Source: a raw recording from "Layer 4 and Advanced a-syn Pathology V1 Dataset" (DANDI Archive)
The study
Alpha-synuclein preformed fibrils, which seed Lewy-like aggregates, were injected into mouse primary visual cortex (V1), and neuronal calcium was later imaged there in living mice.

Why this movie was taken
It is one of many recordings made to follow V1 activity at a late stage after injection. It shows live Thy1-jRGECO1a mouse 1166 at 12 months; the file does not say whether it received fibrils or was a control. Two-photon imaging shows jRGECO1a, a red calcium indicator in excitatory neurons that brightens when they fire; it does not label aggregates. The run is labelled DG, read as drifting gratings; stimulus times are not stored. Left: fluorescence at fixed contrast. Right: same field, dF/F above each pixel's 30th percentile in this clip, black 0% to white +28%; drops below baseline stay black. Fine speckle is noise; embossed edges are tissue motion. Frames were rigidly aligned (largest shift 7 px) and smoothed in space and time. The 150 frames cover 59.6 s, 0.4 s apart, each averaging four 10 Hz raw frames (622-1221 of 1500), so brief events are blurred. No spatial scale; the view may be rotated or mirrored.

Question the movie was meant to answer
What calcium activity, if any, do V1 excitatory neurons show during a visual stimulation run at this late time point?

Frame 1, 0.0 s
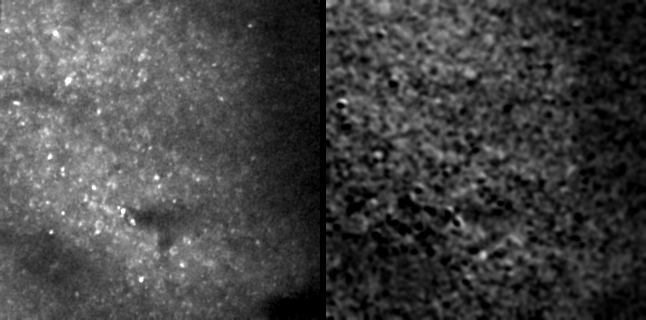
These are excitatory neurons of mouse primary visual cortex, embedded in a felt of their own dendrites and axons and crossed by blood vessels. When such a neuron fires, voltage-gated channels admit calcium, which binds jRGECO1a and brightens it; the signal then outlasts the spikes by a few hundred milliseconds or more while pumps and buffers clear the calcium. In healthy V1, drifting gratings drive sparse subsets of neurons tuned to orientation and direction. The run asks whether such firing survives this late, when seeded alpha-synuclein, if this animal received it, could have impaired synapses or killed cells.

At this moment the tissue looks mostly quiet. Diffuse indicator fluorescence fills the neuropil, few cell bodies are distinct, and the branched dark gap is probably a vessel absorbing or shadowing light. The small, steady-looking bright spots may be indicator held in lysosomes, known for red sensors of this family, or age-related lipofuscin; they need not be active neurons, and they cannot be read as aggregates. In dF/F, the strongest signals are paired bright and dark edges, which fit slight tissue displacement. A few rounder, weak patches could be active somata or processes, but one frame cannot separate them from noise, and the visual stimulus state is unknown.

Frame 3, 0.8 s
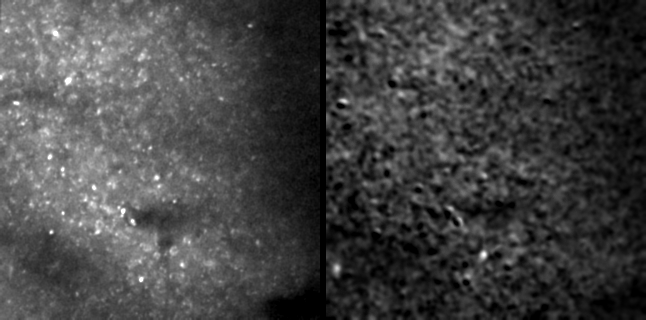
Most of this excitatory network stays quiet, but one or two small sites now look like candidates for calcium entry. In the dim tissue at the field's edge, beyond the band of bright puncta, a compact dF/F spot was absent at the start, faint at 0.4 s and clear now. It has no dark partner, so a neuron or process that has begun to fire explains it better than displacement. A steady rise over two or three frames fits spikes opening voltage-gated channels repeatedly, and it makes a chance noise peak less likely, although the tissue is dim.

Near the vessel-like gap, a second spot has stayed raised since the start and now stands out more sharply. Persistence makes random speckle less likely, so this may be a continuing or repeated response. A rounder patch seen at the start has faded over 0.8 s, as calcium clearance would produce, but its dark rim also allows a small focus or position change. The paired edges persist, still indicating displacement. Without stimulus times, none of this can be called grating-driven.

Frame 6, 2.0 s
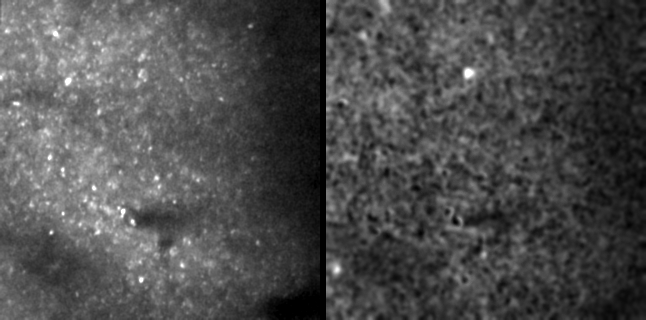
One excitatory neuron has now very probably fired, most likely a short burst. In the upper tissue, a compact site begins to rise at 1.2 s, reaches the +28% display ceiling by 1.6 s and stays there at 2.0 s. It coincides with a small ring-like body in the raw fluorescence, as expected when cytosolic indicator surrounds a dimmer nucleus, and has no dark partner. Spikes arriving faster than calcium is cleared would explain the rise and hold, though the ceiling hides the true peak.

The spot near the vessel-like gap stays bright to 1.6 s and has largely faded by 2.0 s, consistent with calcium clearance after firing ended. The site in the dim edge tissue remains raised for over a second, making a chance noise peak unlikely. Their staggered timing suggests sparse rather than synchronous activity. The faint general brightening could be neuropil input, but the paired edges weaken as it appears, so a position or focus change remains possible.

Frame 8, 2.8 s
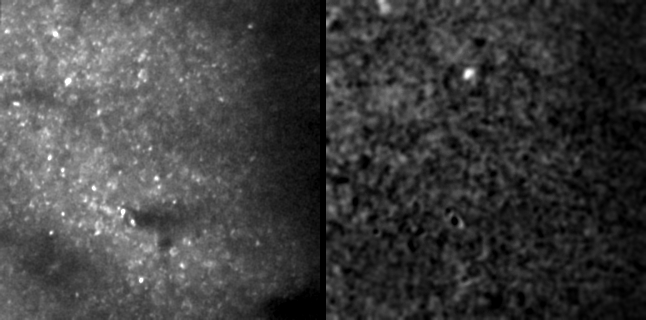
The strongly responding upper neuron is probably just starting to clear its calcium. Its soma stays at the display ceiling through 2.4 s and is slightly smaller but still very bright at 2.8 s. More than a second of elevation suggests several spikes or repeated firing, with indicator decay prolonging the signal. The site in the dim edge tissue weakens by 2.4 s and has largely faded by 2.8 s, as expected when calcium entry stops and pumps and buffers catch up. A patch at the upper tissue margin strengthens at 2.8 s, possibly another cell or process, though motion at the edge could mimic this.

The diffuse signal drops across most of the field between 2.4 and 2.8 s. Shared neuropil input may have ended, but the vessel-like gap and the dark lower tissue fall by about the same fraction, roughly 3%, as the tissue around them. Out-of-focus neuropil light would reach those places too, so this fits neuropil, but it does not rule out a focus or illumination change. The active soma outlasts the drop, so its response is not merely neuropil contamination.

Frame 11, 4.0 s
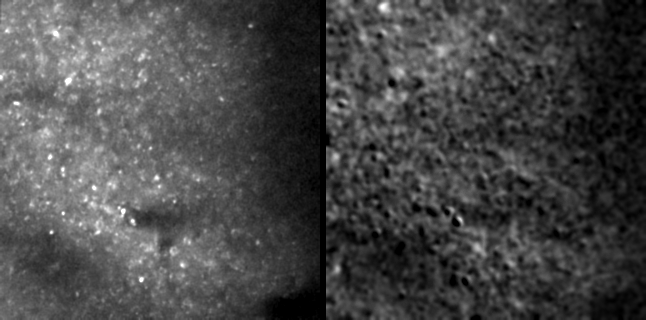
The strongly responding upper neuron has stopped firing and cleared most of its calcium. Its dF/F drops sharply between 2.8 and 3.2 s, and by 3.6 to 4.0 s only a faint spot is left, close to its level before the burst. A fall this quick fits the indicator: in Thy1-jRGECO1a mice, V1 responses halve within about 0.1 to 0.2 s of the last peak [PMC6181368]. It supports the earlier reading of a real burst confined to one cell.

The patch at the upper tissue margin stays raised and strengthens throughout, so a second cell or process is probably active there, though its edge position still leaves motion possible. The site in the dim edge tissue, cleared by 3.2 s, begins to rise again at 4.0 s, so it probably fires repeatedly.

The diffuse signal stays low at 3.2 and 3.6 s, then rises at 4.0 s by a few per cent almost everywhere, including the vessel-like gap. Renewed shared neuropil input could do this, with out-of-focus light filling the gap. However, paired edges at the bright puncta reappear from 3.6 s, so the tissue also shifted. A movement of the animal could cause both, since locomotion is known to increase V1 pyramidal responses [PMC5030095], but behaviour is not recorded here.

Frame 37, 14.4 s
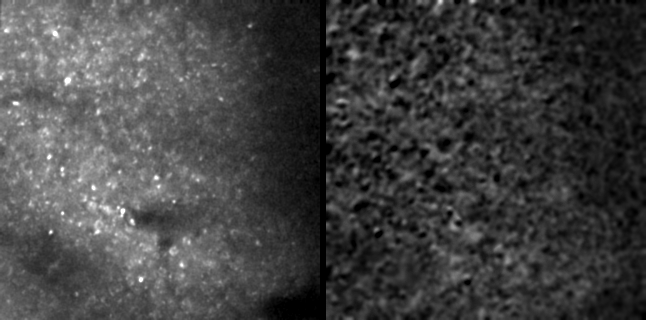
The strongly responding upper neuron fires two more bursts, and then a whole series of excitatory neurons around it is recruited. The ring-like cell is bright again at 5.2 to 6.0 s and, more strongly than before, at 8.0 to 8.8 s, so it bursts about every 3 s. From 8 s other compact sites light one after another: two in the upper tissue at 8.0 to 8.4 s, one in mid-field and one below the bright puncta at 9.2 s, more near the vessel-like gap and in the upper tissue at 10.0 to 10.8 s, and another upper group at 12.0 to 12.4 s. One upper site stays raised, with small dips, from about 9 to 12.4 s; most others last about a second. At 13.6 s a neighbour that joined from about 12.4 s peaks almost alone, and it is still faintly raised at 14.4 s. The earlier picture of purely sparse firing was too narrow, but this is staggered recruitment rather than one synchronous event.

Neuropil brightens at 10.4 and 12.0 s, consistent with shared synaptic drive. Fine detail blurs from 8.4 to 12.0 s, so the tissue was moving: the animal may have moved, and locomotion is known to increase V1 pyramidal responses [PMC5030095]. Motion makes the upper margin unreliable, but the sites' separate timings favour real firing. Without stimulus times, grating tuning remains untested.

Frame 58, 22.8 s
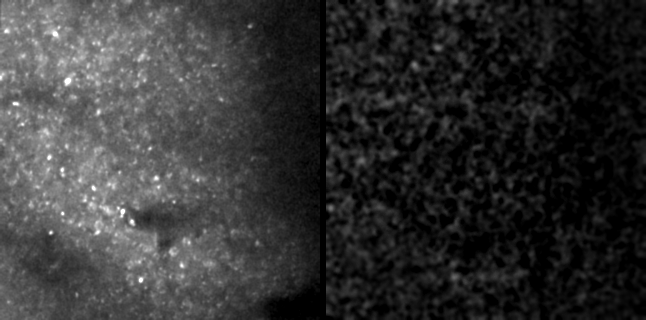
Excitatory neurons have gone through two more loosely grouped responses, near 18 and 21.6 s, and are now mostly quiet again. At 17.6 to 18.4 s neuropil brightens across the field while one site toward the dim side and then one in the upper tissue light up. In the second episode, a pair of neighbouring upper sites, raised by 20.4 to 20.8 s, strengthens through 21.2 s. More sites, including some among the bright puncta, join by 21.6 s. Most have faded by 22.4 s, when two sites that had fired near 10 s stand out again and then weaken by 22.8 s. This staggered recruitment fits calcium entry in separate cells or processes.

The neuropil peaks at 14.0, 18.0 and 21.6 s are about 4 s apart, as a repeating input would produce. At 21.2 s upper neuropil has risen while the vessel-like gap and dark lower tissue have not yet. The bright puncta gain no brightness of their own as the diffuse signal swings, and fine detail keeps its contrast, so a light or focus change explains these swings poorly.

The near-loss of dF/F at 19.2 s is therefore probably a trough of neuropil activity: the field falls over more than a second, from about 18.0 to 19.6 s, and the display cuts off below baseline. A thin streak beside the vessel-like gap from 20.0 to 20.8 s ends in the spot that was raised at the start; it could be an active dendrite or a shifting vessel wall.

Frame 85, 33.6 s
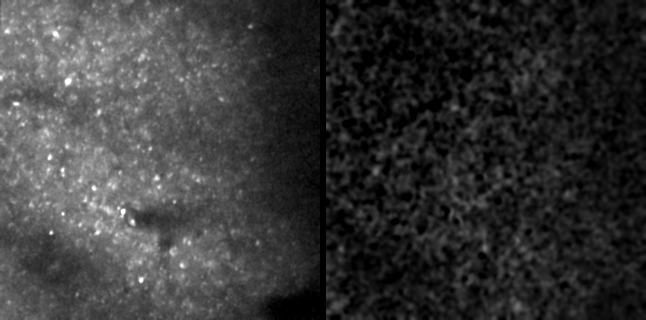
Small numbers of excitatory neurons or their processes still fire intermittently against a mostly quiet field. The clearest case is a compact mid-field site at 28.4 to 28.8 s: it has no dark partner, outlasts the fall in its surroundings and is fading by 29.2 s. A compact upper site seen at 22.8 s is bright again at 30.4 s and gone by 31.2 s. It had also lit at 18.4 s, so the same cell probably fires repeatedly. At 31.6 s two more sites rise, one of them at the position of the ring-like neuron, well below its early strength. Both outlast the fall in background at 32.0 s and clear by 32.8 s, a decay that fits calcium removal after brief firing. A weaker candidate appears at 33.2 s and persists at 33.6 s.

Broad rises recur at 26.0 and 30.0 to 30.4 s, again about 4 s apart, with a smaller one at 28.0 s. The last reaches nearly the whole field and collapses by 31.2 s. The bright puncta still do not scale with it and detail stays sharp, so shared neuropil calcium is likelier than a focus or illumination change. Slanted streaks at 31.6 to 32.0 s, and a patch beside a bright punctum at the tissue margin, point to a small displacement at that moment.

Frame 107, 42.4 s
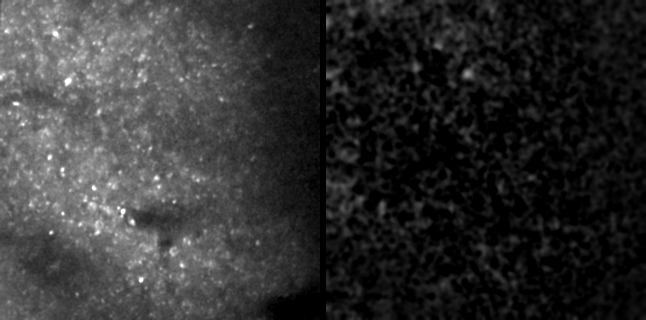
Excitatory neurons in the upper tissue have just gone through another grouped response, and at 42.4 s the ring-like neuron still holds calcium after its surroundings have gone quiet. The diffuse signal rises from 40.8 s, becomes strongest in the upper tissue at 41.6 to 42.0 s, then collapses by 42.4 s. The surviving site is at the position of the early bursting cell and already stood out at 42.0 s, so that cell probably fired again late in the response, at less than half its early strength.

Two weaker episodes come first. Neuropil rises at 34.0 to 34.4 s with a mid-field site, then again at 38.0 to 38.4 s. In the second, a mid-field site close to the first one and a broader patch beside it outlast the falling background at 38.8 s and fade by 39.2 s.

These three rises keep the roughly 4 s spacing, which suggests a repeating input to the neuropil. The near-blank dF/F between them, at 35.6 to 36.0 and 40.0 to 40.4 s, marks troughs rather than loss of cells or of focus: fine detail stays as sharp as before. The few specks left hold their positions and need not be firing. The margin spot at 41.6 s, near a bright punctum, remains ambiguous.

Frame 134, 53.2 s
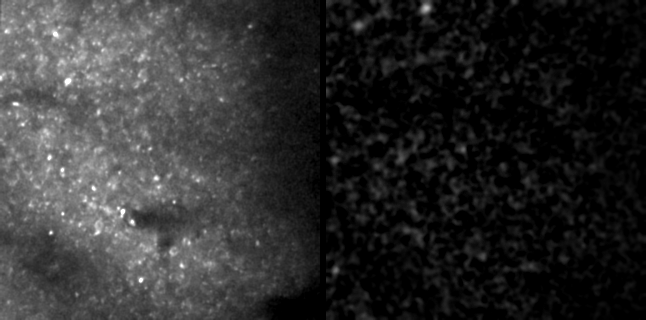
Excitatory neurons keep firing in small numbers, and the strongest local response in this stretch comes from one cell or process among the bright puncta. It appears at 46.0 s, peaks at 46.4 s and clears after 46.8 s, with no dark partner of matching strength. The ring-like neuron also rises faintly at 46.4 to 46.8 s. Before them, a small site near the vessel-like gap stands alone at 43.6 to 44.0 s, and the site in the dim edge tissue is raised from about 44 to 45.6 s.

At 49.2 s several upper-tissue sites are raised together with the neuropil, as is the spot below the vessel-like gap that was bright at the start. By 49.6 s some upper sites have faded, while one farther from the margin remains bright. A site among the bright puncta that had fired near 10.8 s persists through 50.8 s despite the falling background, then almost disappears, probably as calcium clears. From 52.4 s two compact sites near the upper margin lead the next return and stand out at 53.2 s as the background falls; the margin keeps this tentative.

Neuropil rises near 46, 49.2 and 52.8 s, still roughly every 4 s. The near-blank dF/F at 51.2 to 51.6 s is a trough in that cycle, deepened by a slow decline in brightness that may be bleaching; raw fluorescence and sharp detail remain, so this does not show cell loss.

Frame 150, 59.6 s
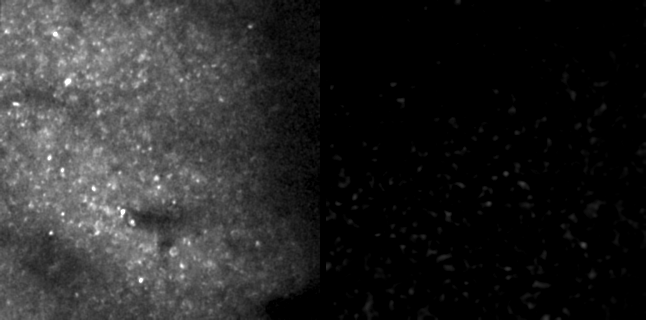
The excitatory network ends the clip quiet, after a few cells or processes fired in sequence. A compact site in the upper tissue is raised at 57.2 and 57.6 s and has mostly faded by 58.0 s; it sits where a site stayed raised from about 9 to 12.4 s. As it fades, two sites among the bright puncta near the vessel-like gap begin to rise; they peak at 58.4 s and are gone by 59.2 s. One of them is the site that fired strongly at 46.4 s. They lack clear dark partners, so brief firing followed by calcium clearance fits better than displacement.

The broad rise from 57.2 to 58.4 s is the weakest of the series and extends into the dim edge and lower tissue. The near-blank dF/F at 55.6, 56.8 and 59.2 s probably combines low neuropil activity with a slow decline of about 10% over the clip, as bleaching would give; raw fluorescence and fine detail persist throughout.

Overall, some V1 neurons very probably still fire at 12 months, singly and in loose groups, and the neuropil rises and falls about every 4 s. Grating tuning and any effect of fibrils remain untested here.

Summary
Firing opens voltage-gated calcium channels in these V1 excitatory neurons. Calcium brightens jRGECO1a, then pumps and buffers clear it. One upper-tissue neuron, with a ring-like soma, very probably fired three bursts, peaking near 2.4, 5.6 and 8.4 s at roughly 25–35% above its surroundings, and responded weakly at 31.6, 42.4 and 46.8 s. From 8 to 13.6 s a dozen or so other sites lit in sequence while the tissue moved; one stayed raised from about 9 to 12.4 s. About three quarters of the strongest local responses fall in the first 14 s. Later ones are smaller and scattered, such as those at 18.4, 28.8, 46.4 and 58.4 s. The neuropil rises and falls about every 4 s throughout. The near-blank periods (19.2, 35.6, 40.0, 51.2 s and the end) are troughs of this cycle, deepened by a slow decline of about 10% that may be bleaching. Raw fluorescence and fine detail persist, so they do not show cell loss.

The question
The movie answers this partly. Some excitatory neurons very probably still fire at 12 months, singly and in loose groups; the best evidence is the ring-like neuron's repeated bursts, which outlast the neuropil and have no dark motion partner. Neuropil activity is probably visually driven. Its 4 s rhythm also appears in another grating run of this mouse, at the same point of the cycle counted from the start of recording, and is absent from its spontaneous run. Bright puncta do not scale with the swings and detail stays sharp, which argues against light, focus or blood-volume changes. In other mice, V1 neuropil follows gratings more reliably than nearby cell bodies do [PMC5519560]. Without stimulus times the clip cannot show that single cells follow the rhythm or are tuned; without treatment identity it cannot show a fibril effect.

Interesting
1. Neuropil brightens about every 4 s, most regularly after 18 s. A grating cycle of that length is the likeliest cause; a grating run from a second mouse shows a weaker 4 s rhythm and one from a third shows none. I am confident of the rhythm and fairly confident of the visual cause. The stimulus log, aligned to neuropil traces, would settle it.

2. The ring-like neuron bursts three times in 9 s, then responds only weakly. It may prefer stimuli shown early, or have been boosted by arousal or movement. The recurrence is well supported; its cause is a guess. Its trace over all 1500 frames, aligned to grating direction and running speed, would test this.

3. Most strong local responses cluster before 14 s, and many coincide with the largest tissue movement. Locomotion is known to increase V1 pyramidal responses [PMC5030095], but moving tissue can also bring cells into focus. Sequential timing favours firing; the link to behaviour is a guess. Running or pupil recordings and a calcium-insensitive reference would separate these.

